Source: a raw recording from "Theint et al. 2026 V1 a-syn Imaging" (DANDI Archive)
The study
Lewy body dementias involve alpha-synuclein aggregates in cortical neurons and impaired visual perception. Thy1-jRGECO1a mice were injected in primary visual cortex (V1) with alpha-synuclein pre-formed fibrils, which seed aggregates, or a control solution, then imaged awake through a cranial window over the following months.

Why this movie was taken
It samples activity during visual stimulation 6 months after injection in head-fixed mouse 933, upper layers of V1. The file does not say which injection this mouse got. Left: jRGECO1a fluorescence, brighter when neurons and their processes fire; aggregates are not reported. Right: same field, dF/F above each pixel's 30th percentile in this clip, 0% black to +60% white; faint flickering grain is photon noise. Gratings in one of 8 directions were shown to the opposite eye for 1 s, with 3 s gray between; onsets and directions are not in the file. 150 frames, 0-59.6 s, about 0.4 s apart, each averaging 4 raw frames (10 Hz), an excerpt of a longer recording. Frames were aligned in-plane; motion in depth remains. Smoothed; bleaching not corrected. Pixels 1.1 µm.

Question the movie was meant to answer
How does cortical alpha-synuclein pathology affect spontaneous and visually evoked neuronal activity in V1, and what activity is seen here while gratings are shown?

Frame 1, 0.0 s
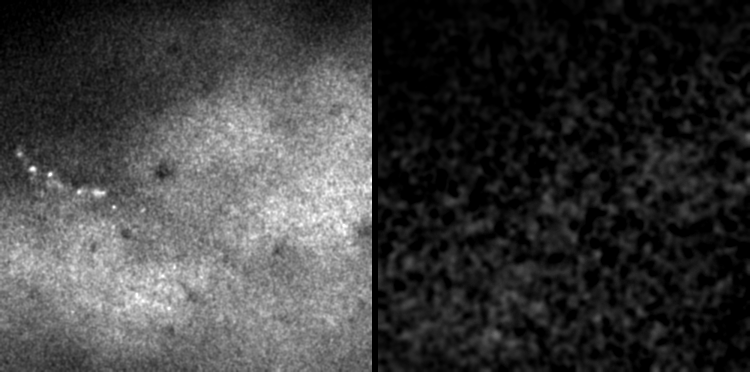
The upper layers of V1 appear here mainly as neuropil, a dense felt of dendrites and axons from Thy1-jRGECO1a neurons, giving a diffuse haze with few resolvable cell bodies. When these neurons fire, calcium enters through voltage-gated channels and, at synapses, NMDA receptors, and jRGECO1a brightens within tens to hundreds of milliseconds. It then fades quickly: in V1 somata of Thy1-jRGECO1a mice the half-decay was 110-180 ms (PMC6181368), so one 0.4 s sample is enough to lose most of a signal. In healthy V1, a grating drives neurons tuned to its orientation or direction, and neuropil responds to gratings more reliably than single somata do (PMC5519560), while locomotion and arousal can lift activity across the whole network. The experiment asks whether seeded alpha-synuclein aggregates alter this evoked and spontaneous firing; neither aggregates nor this mouse's injection can be read from the image.

At the start the local network is fairly quiet: dF/F is mostly noise-level grain, with only a faint, broad elevation in parts of the brighter neuropil and no distinct cell or process firing. The small dark spots are probably capillaries in cross-section or unlabelled somata. The dim region probably lies under a surface vessel or partly in the meninges, since the plane seems shallow. The row of bright puncta along its border shows no matching dF/F signal, so it is probably not active boutons. It may be autofluorescent material in perivascular or meningeal cells, or jRGECO1a itself, which collects in bright, less responsive lysosomes of neurons (PMC4846379).

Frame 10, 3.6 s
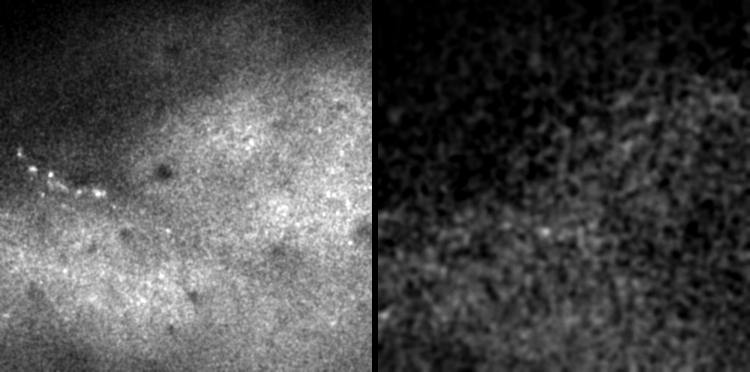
The neuropil first falls quieter and then gains calcium signal together over a wide area. The faint elevation seen at the start is gone by 1.2-1.6 s, dF/F edges up by 2.4 s, and at 3.6 s a weak, diffuse rise covers most of the brighter neuropil while the dim region stays near baseline. Many dendrites and axons, each contributing a little, would give this haze without any resolved soma. A grating response or a brief arousal or locomotion change could drive it, but stimulus onsets are unknown. A depth shift is a real alternative, because some dark spots and fine bright points change in the raw image at the same time.

One small point brightens at 2.4 s, weakens at 3.2 s and returns at 3.6 s in the same place, so it may be a bouton or a dendrite cut in cross-section that is repeatedly active, or one moving through focus. The bright row of puncta still shows no matching dF/F, which fits a non-neuronal source.

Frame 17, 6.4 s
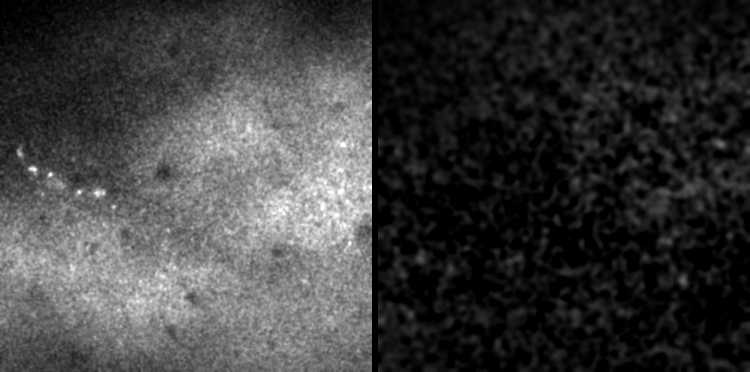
The neuropil stays active until about 5.6 s, then its calcium signal falls back. The rise peaks at 4.0-4.4 s, roughly 11-12% above baseline, and holds near 10% to 5.6 s in the neuropil below the bright puncta. It is mostly gone there by 6.4 s, leaving a weak remnant farther right. With an onset near 2.0 s, the episode lasts about 4 s, long for a single 1 s grating plus jRGECO1a decay. A slower arousal or locomotion change, or a response on top of one, therefore seems at least as likely. The fall within 0.4-0.8 s is compatible with calcium clearance and indicator decay.

A local signal stands out within the haze: a diffuse patch in the lower neuropil about 14 µm across appears at 4.8 s, peaks near 50% at 5.2 s, is weaker at 5.6 s and gone by 6.0 s, with a smaller bright spot below it. Its size would suit an out-of-focus soma or a clump of co-active dendrites; without a ring or sharp outline it cannot be called a firing cell. The recurring point persists at 4.0 s, weakens at 4.4 s and is gone by 4.8 s, perhaps a bouton or dendrite. Depth motion remains an alternative, since the dim region lifts in proportion at 4.0-4.4 s and again at 6.4 s.

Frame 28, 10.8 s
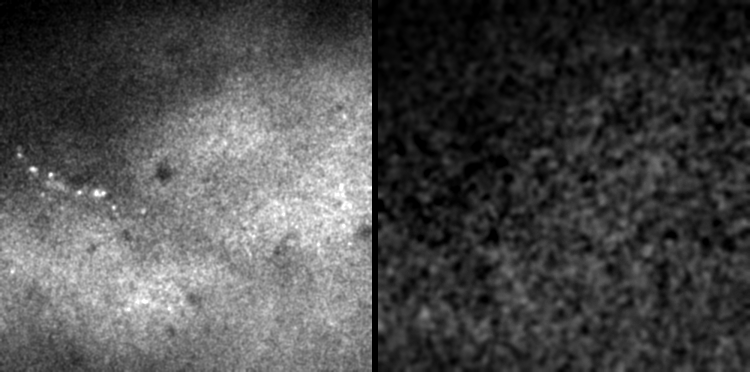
The neuropil drops to its quietest so far and then regains calcium signal over a wide area. dF/F fades through 7.2 s and is almost absent at 8.0 s. It returns at 8.8-9.2 s as weak patches, mainly in the neuropil near and below the row of bright puncta, while the neuropil farther right lags. By 10.0 s the rise has become broad, and it persists at 10.8 s, about 10% above baseline. No soma stands out, so many weakly active dendrites and axons probably add up to this haze.

The two broad rises begin roughly 7 s apart, but two gradual onsets are too few to say whether the activity follows the 4 s grating cycle, and an arousal or locomotion change remains just as possible. The dim region rises by a similar fraction at 10.8 s, so it cannot serve as an inactive reference. It may contain dim neuropil of its own or share a focus change. The staggered spread might be recruitment across the network, but tissue tilting through focus could look similar.

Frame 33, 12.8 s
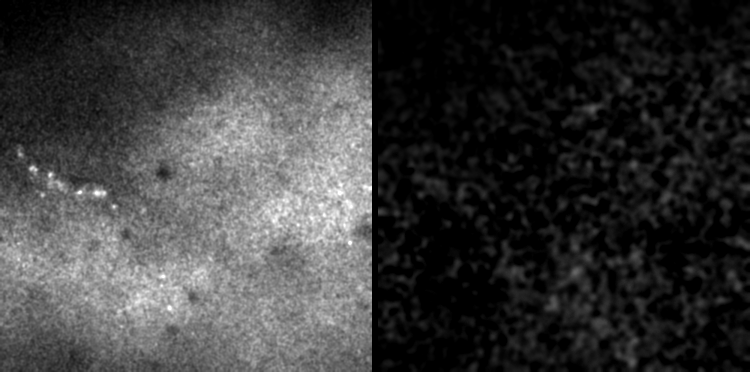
The neuropil's second broad rise subsides over this interval, returning most of the network close to baseline by 12.8 s. The haze is widespread at 10.8 s, breaks into weaker patches at 11.2-11.6 s as the dim region and adjoining neuropil fall first, lifts slightly again at 12.0 s, then drops at 12.4 s. Counting from 8.8 s, this episode lasts about 3.5 s, similar to the first. That length suggests sustained or repeated weak firing rather than one brief volley followed by jRGECO1a decay, though an arousal change and a grating response remain inseparable.

At 12.0 s one small spot in the lower neuropil brightens in both dF/F and raw fluorescence and is gone by 12.4 s. It may be a bouton or dendrite firing briefly, or one crossing focus. No soma lights up. The uneven, partly band-like signal at 12.0 s and changing raw puncta keep motion a serious explanation for some of the patchiness.

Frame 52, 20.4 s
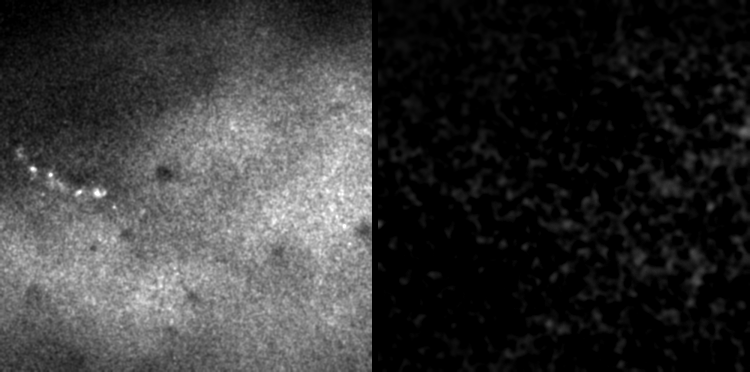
The neuropil fires in one abrupt, short episode and then a weaker, slower one. It is almost silent at 13.6-14.0 s, when only neuropil near the row of puncta and parts of the dim region keep a faint signal. At 14.4 s calcium signal jumps across nearly the whole field, by about 14% in one sample, the steepest rise so far. It holds at 14.8 s, is nearly lost by 15.2 s and is silent again at 15.6 s. So brief an event suits a synchronous volley across many dendrites and axons, which a grating or sudden arousal could drive. The fast loss needs no special cause, because jRGECO1a decays within a few hundred milliseconds.

A weak signal then returns at 16.0-16.4 s around and below the puncta and reaches its maximum, about 7%, at 18.0 s before fading by 19.2 s. A dip to near silence at 20.0 s is followed by a faint remnant on the right at 20.4 s. The slower episode could be a shift in arousal or repeated weak drive.

One point in the lower neuropil brightens by nearly 50% at 14.4 s, matches a raw punctum and is gone by 14.8 s, perhaps a bouton or dendrite taking part in the volley. No soma lights up.

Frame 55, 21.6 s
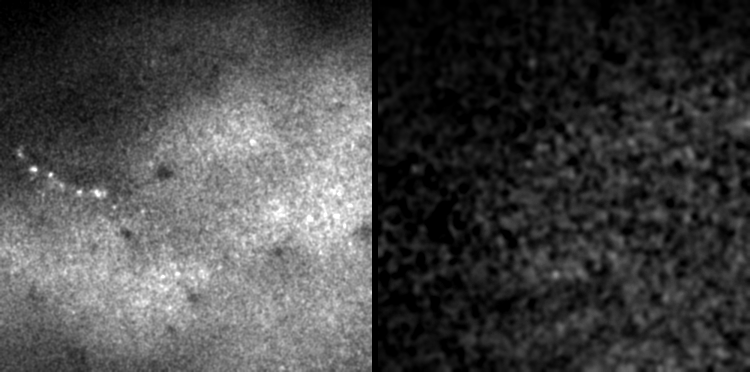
The neuropil gains calcium signal again, unevenly, in a new broad rise. The weak remnant on the right grows at 20.8 s to include central neuropil while the lower left stays silent. Signal dips slightly at 21.2 s, then jumps by about 7% at 21.6 s across the right and lower neuropil, remaining weakest below the row of puncta. Renewed weak firing in many processes can account for this, since jRGECO1a is fast enough to follow a dip and recovery between samples.

The right-hand neuropil now leads, whereas it lagged as the second rise began, so there is no fixed recruitment sequence. This rise begins about 7 s after the abrupt volley of 14.4 s, with a slower episode between them, so the spacing of rises is irregular so far. Whether a grating or an arousal change drove this one cannot be told from it alone.

One point in the lower neuropil brightens in raw fluorescence and dF/F at 21.6 s: a firing bouton or dendrite, or one entering focus. No soma lights up.

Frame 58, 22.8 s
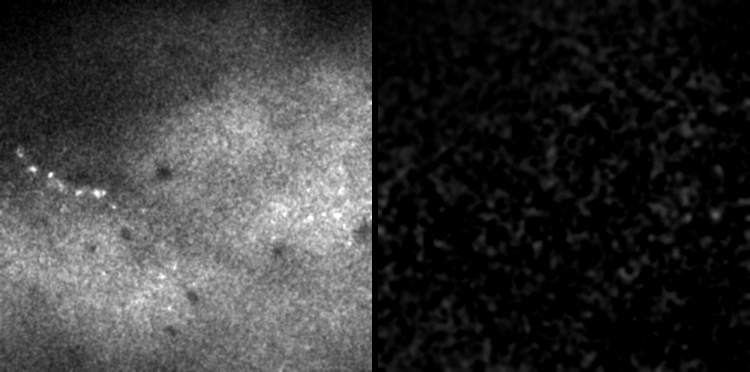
The neuropil completes this broad calcium rise and falls nearly silent. The signal is strongest at 22.0 s, about 10% above baseline, when the neuropil below the row of puncta joins in and a diffuse patch forms in the lower neuropil. It weakens at 22.4 s and is almost gone at 22.8 s. Counting from 20.8 s, the rise lasts about 2 s and its strong part only about 1 s, which could fit a single 1 s grating response. The abrupt loss is compatible with firing simply stopping, given jRGECO1a's fast decay. The dim region falls too, so a depth change cannot be excluded, but the row of bright puncta does not change with the haze, which argues against a field-wide brightness change.

One point in the right neuropil stays elevated from 22.0 to 22.8 s, matching a raw punctum. Outlasting the haze, it may be a bouton or dendrite with its own activity, or one moving into focus. A faint ring in the lower neuropil at 22.8 s, where a diffuse patch lay at 22.4 s, could be a soma's cytoplasm but is too close to noise to count.

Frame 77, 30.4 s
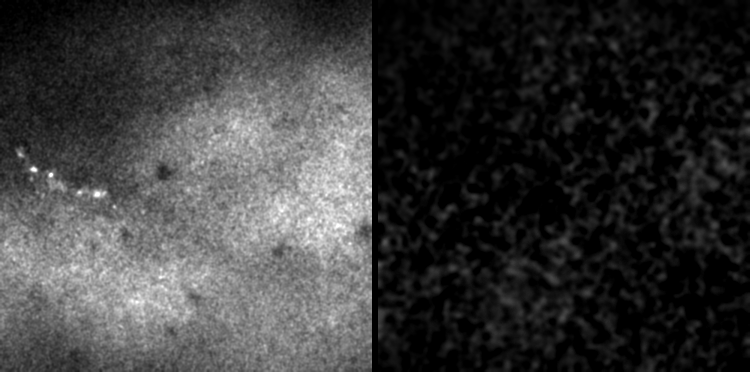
The neuropil goes through several brief calcium rises separated by the deepest silence so far. After a weak local rise near 23.6 s, strongest in the lower left, the haze thins to patches at 24.4-25.6 s. It strengthens at 26.0-26.4 s, especially on the right, then collapses at 26.8 s. By 27.2 s the whole neuropil is about 10% below baseline and the dim region is down as well, and the depression still holds at 27.6 s on the right. Signal returns at 28.0 s below the puncta and in the lower centre, spreads at 28.4 s, fades by 29.2 s, rises once more at 30.0 s and weakens at 30.4 s.

The sharp loss at 26.8 s comes 4.0 s after the one at 22.8 s, and the rises at 22.0, 26.0 and 30.0 s are also 4 s apart. That is the grating period, so part of this firing may follow the stimulus, though three events are few. The trough at 27.2 s could be a pause in ongoing firing across the network. The bright puncta do not dim with it, which argues against a simple brightness loss, while a depth change stays possible.

The right-hand point is still elevated at 24.0 s. A point near the upper central border brightens at 26.0-26.4 s and another in the lower neuropil at 26.0 s, perhaps boutons or dendrites. No soma lights up.

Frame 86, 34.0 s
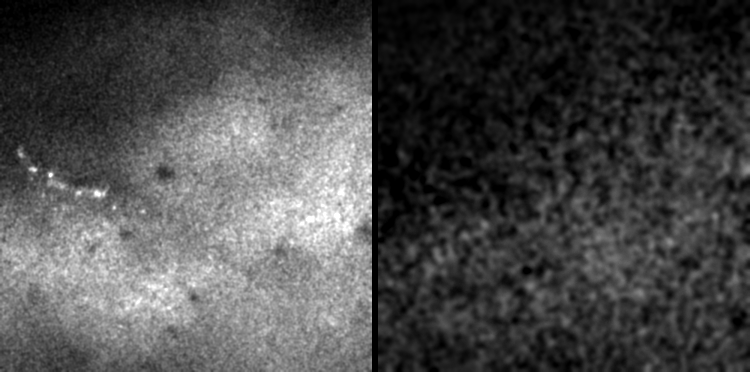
The neuropil stays mostly quiet for about 3 s, then abruptly gains calcium signal across nearly the whole network. Weak patches move from the right at 31.2 s to the lower left and centre at 32.0 s, and little remains at 33.6 s. By 34.0 s the haze is broad, about 11% above baseline, strongest in the centre and right and weakest above the row of puncta.

This rise of about 10% within 0.4 s is one of the steepest yet, second to the one at 14.4 s. jRGECO1a could follow a synchronous volley across many dendrites and axons that fast, so a grating response or sudden arousal or movement fits better than a slow drift in state. It falls 4.0 s after the rise at 30.0 s, and 8 and 12 s after those at 26.0 and 22.0 s, which strengthens the case for a part locked to the grating cycle. The dim region also lifts by a similar fraction, but the bright puncta do not, so a field-wide brightness change is unlikely. A focus shift is less easily excluded.

Single points brighten at different sites at 31.2, 31.6 and 32.0 s. The 31.6 s point matches a raw punctum, perhaps a briefly active bouton or one crossing focus. No soma lights up.

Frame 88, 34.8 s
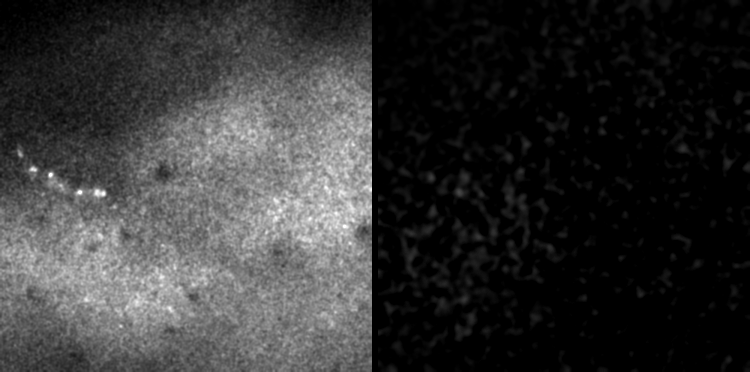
The neuropil's abrupt calcium rise is short: it stays broad through 34.4 s, with a shift toward the right and upper right, then nearly vanishes by 34.8 s. Only a faint signal remains in the neuropil below the row of puncta. The whole episode lasts about 1 s, compatible with one brief volley across many dendrites and axons, perhaps driven by a grating.

The loss of about 12% within one sample can be explained by firing alone. With a half-decay of 110-180 ms in V1 somata (PMC6181368), jRGECO1a would leave only a small fraction of its signal after 0.4 s once the processes stop together. The dim region falls too, but the neuropil's fine structure and the bright puncta hold steady, so there is no clear sign that tissue moved out of focus here. The steep onset can therefore still be read as a synchronous volley. This sharp end comes 8 s after the one at 26.8 s and 12 s after that at 22.8 s, again whole grating cycles.

One point in the right neuropil is raised at both 34.0 and 34.4 s, then gone, perhaps a bouton or dendrite in cross-section. No soma lights up.

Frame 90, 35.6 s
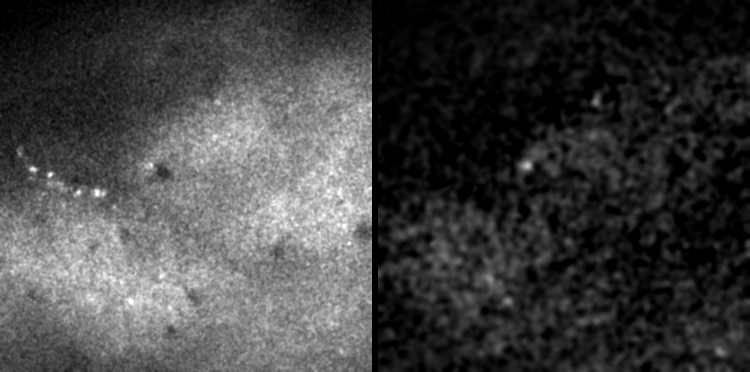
The neuropil regains calcium signal almost immediately. It is nearly silent at 34.8-35.2 s, but by 35.6 s a haze covers the neuropil below the puncta, about 10% above baseline there, and reaches more weakly into the centre and hardly at all into the right. This onset comes about 1.6 s after the last one, too soon for a second grating, so at most one of the two can be a grating-onset response. A response to grating offset, or arousal- or locomotion-linked firing, remains possible. Its concentration on one side, unlike the field-wide volley before it, suggests a different set of active processes.

Several points brighten with the haze. The strongest, beside a dark spot that is probably a capillary or an unlabelled soma, matches a new raw punctum and may be a bouton or dendrite firing, though entering focus would look alike. Another, near the upper central border, lies where a point brightened at 26.0-26.4 s, as a repeatedly active bouton or dendrite would. The dim region rises by nearly as large a fraction as the neuropil average, so it does not separate activity from motion. No soma lights up.

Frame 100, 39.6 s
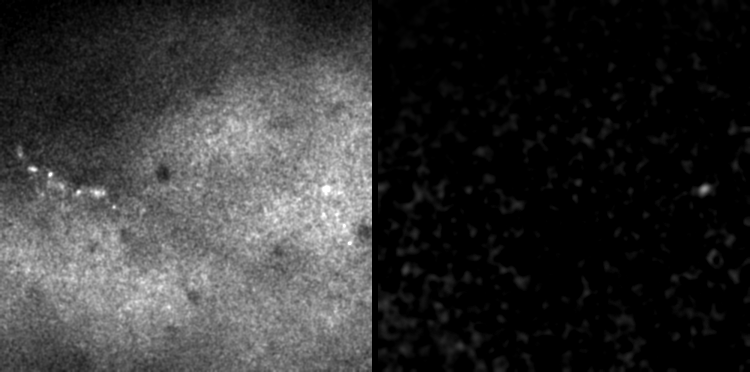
The neuropil sustains this calcium rise for about 3 s before falling nearly silent. A weak haze persists at 36.0-36.4 s, strengthens in the lower neuropil at 36.8-37.2 s, extends to the right by 37.6 s and is broadest at 38.4 s. It then drops at 38.8 s, exactly 4 s after the fall at 34.8 s, and is almost gone at 39.6 s. Prolonged weak firing across many processes, perhaps with arousal or locomotion, fits the length. The last surge at 38.4 s and its sharp end again match the grating cycle, so a stimulus-linked response may ride on top of it. The dim region rises by a similar fraction at 38.0-38.4 s, so a depth change cannot be excluded.

Points brighten in turn at separate sites: the lower neuropil at 36.8 s, near the upper central border at 37.2 s, the far right at 37.6 s, and a nearby site at 39.6 s. The upper central one is the same site that brightened at 26.0-26.4 and 35.6 s, so it may be a repeatedly active bouton or dendrite. The 39.6 s point matches a raw punctum and stands out while its surroundings are silent, so it may be active independently of the haze, though one entering focus would look alike. The point beside the dark spot is gone by 36.0 s. No soma lights up.

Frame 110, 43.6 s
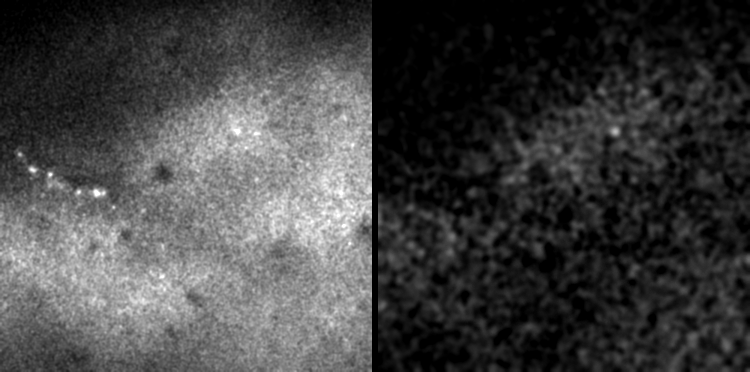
The neuropil carries two weak calcium rises separated by a deep, almost complete silence. A haze returns by 40.4 s, strongest in the lower left, and the right falls quiet at 40.8 s before joining again at 41.6-42.4 s, when the signal is broad but only about 4%. At 42.8 s nearly everything goes dark, dim region included, with the neuropil about 10% below baseline. This collapse comes 4.0 s after the one at 38.8 s and 8.0 s after that at 34.8 s, so sharp falls now recur on the grating cycle. jRGECO1a decays fast enough to follow a network-wide pause in firing. The bright puncta do not dim, which argues against a field-wide brightness change, but a depth change could still deepen the trough.

By 43.6 s the upper central neuropil, along the border of the dim region, leads for the first time, at about 12%, while the upper left of the dim region stays dark. Such local emphasis argues against simple brightening and could reflect a different set of tuned or arousal-driven processes. A point inside this patch matches a new raw punctum, perhaps a firing bouton or dendrite, though neighbouring fine points appear with it, so refocusing is possible. The point at 39.6 s is gone by 40.0 s, and no soma lights up.

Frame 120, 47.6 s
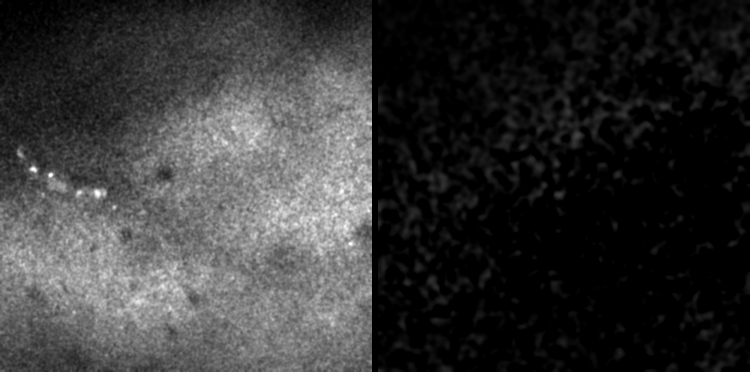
The neuropil's local patch of calcium signal does not last, and the network passes through one more broad rise before going quiet. The upper central emphasis weakens at 44.0 s and is gone by 44.4 s, so that patch was at most a brief response of a local set of processes. Signal thins at 44.8 s, spreads again at 45.6 s, is broadest at 46.0-46.4 s, about 7% above baseline, and falls at 46.8 s. This fall again comes 4 s after the last sharp one, as a response tied to the grating cycle would.

By 47.6 s the right and central neuropil lie about 5-6% below baseline and lose most of their noise grain, while the upper dim region keeps a faint signal. This trough is shallower than those at 27.2 and 42.8 s, so it needs no exceptional cause. However, a pale oval among the row's puncta is at its clearest and the fine structure on the right is altered, so tilt through focus may contribute.

Points brighten in the lower left at 44.0 and 44.8 s, at the far right at 44.8 s, and in the centre at 46.4 s. The lower-left pair lie close together and may be one process firing twice. No soma lights up.

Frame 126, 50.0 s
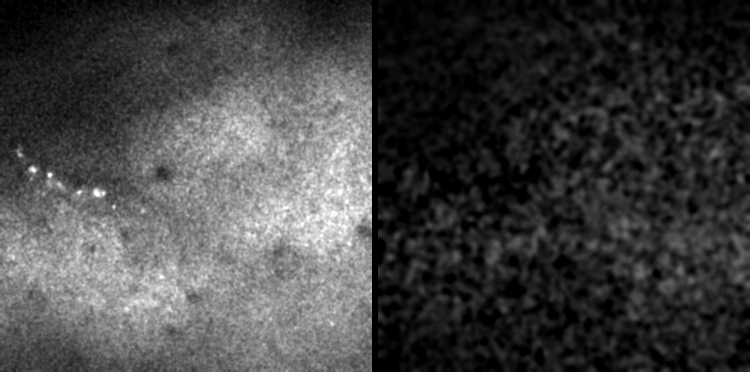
The neuropil stays quiet until 48.8 s, then regains calcium signal across most of the network. This silence is mild, about 2-3% below baseline on average, but at more than 1 s it lasts longer than most earlier ones. During it, only the upper central neuropil bordering the dim region and a few patches on the left keep a weak signal. Patches spread through the centre and lower right at 49.2 s, and the right and upper neuropil join at 49.6 s while the lower left stays silent. By 50.0 s the lower left has joined too, and the average reaches about 7%.

This build-up over about 1.2 s suits increasing weak firing in many dendrites and axons. Its maximum at 50.0 s comes 4 s after the broad signal of 46.0 s, so a response tied to the grating cycle is a reasonable reading, while arousal could also produce a gradual build-up. The return also shows that bleaching did not dominate the fall at 47.6 s. The upper dim region lifts before the lower left at 49.6 s, and the pale oval among the puncta is smaller by 50.0 s, so a focus change may add to the uneven spread. No soma lights up.

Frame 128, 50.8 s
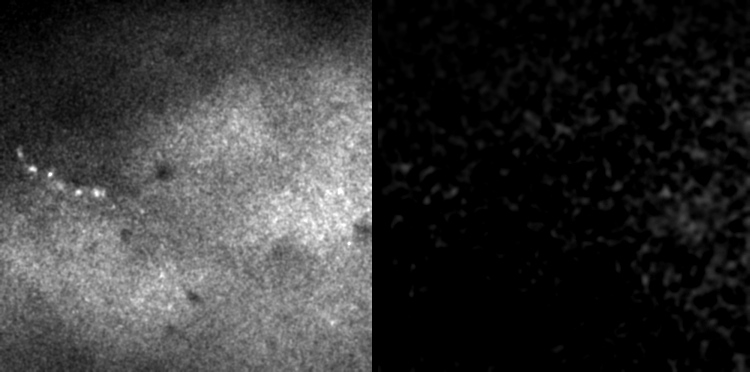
The neuropil loses its broad calcium rise within 0.8 s, unevenly. By 50.4 s the haze has thinned to patches across the network, and by 50.8 s the lower left and lower centre are silent while weak signal persists on the right. Counted from 49.2 s, the episode lasts about 1.5 s, compatible with a brief grating response. Its end at 50.4-50.8 s falls 4 s after that at 46.8 s, again in step with the grating cycle.

The right neuropil also holds a small diffuse patch at 50.8 s that is no weaker than its surroundings were at 50.4 s. jRGECO1a would have lost most of an old signal in that time, so some dendrites and axons there are probably still firing, unless focus has changed.

The lower left loses even its noise grain, about 7% below baseline, though earlier troughs there were as deep. Two dark spots there, probably capillaries or unlabelled somata, become sharper and the fine structure on that side is altered at the same time. A tilt through focus may therefore deepen the loss and exaggerate the left-right difference. No soma lights up.

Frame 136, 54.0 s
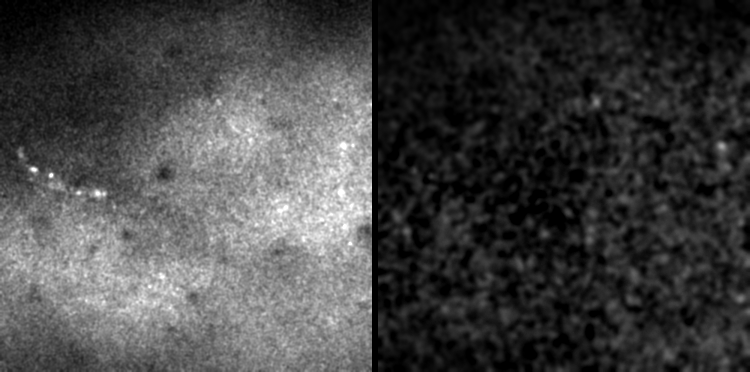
The neuropil falls almost silent, then fires in two separate rises. The patch on the right is gone by 51.2 s, so any firing that outlasted the haze there was brief, and the network lies about 6% below baseline at 51.2-51.6 s. At 52.0 s only faint signal remains near the puncta and upper centre. The lower right leads abruptly at 52.4 s, with the left and upper centre joining at 52.8 s. At 53.2 s the signal drops almost everywhere, leaving faint patches near the puncta. It returns by 53.6 s and is broad at 54.0 s, about 7% above baseline.

The second rise peaks 4 s after the maximum at 50.0 s, as a response tied to the grating cycle would. The first, about 1.6 s earlier, cannot be an onset response to the same cycle, so it may reflect another stimulus phase, arousal or movement. The dim region lifts with the second rise, so some contribution from focus cannot be excluded.

At 54.0 s a point in the far right neuropil matches a bright raw punctum; it may be a firing bouton or dendrite, or one entering focus. A point near the upper central border brightens at 53.6-54.0 s at the site that did so at 26.4 and 37.2 s, which favours one repeatedly active process. No soma lights up.

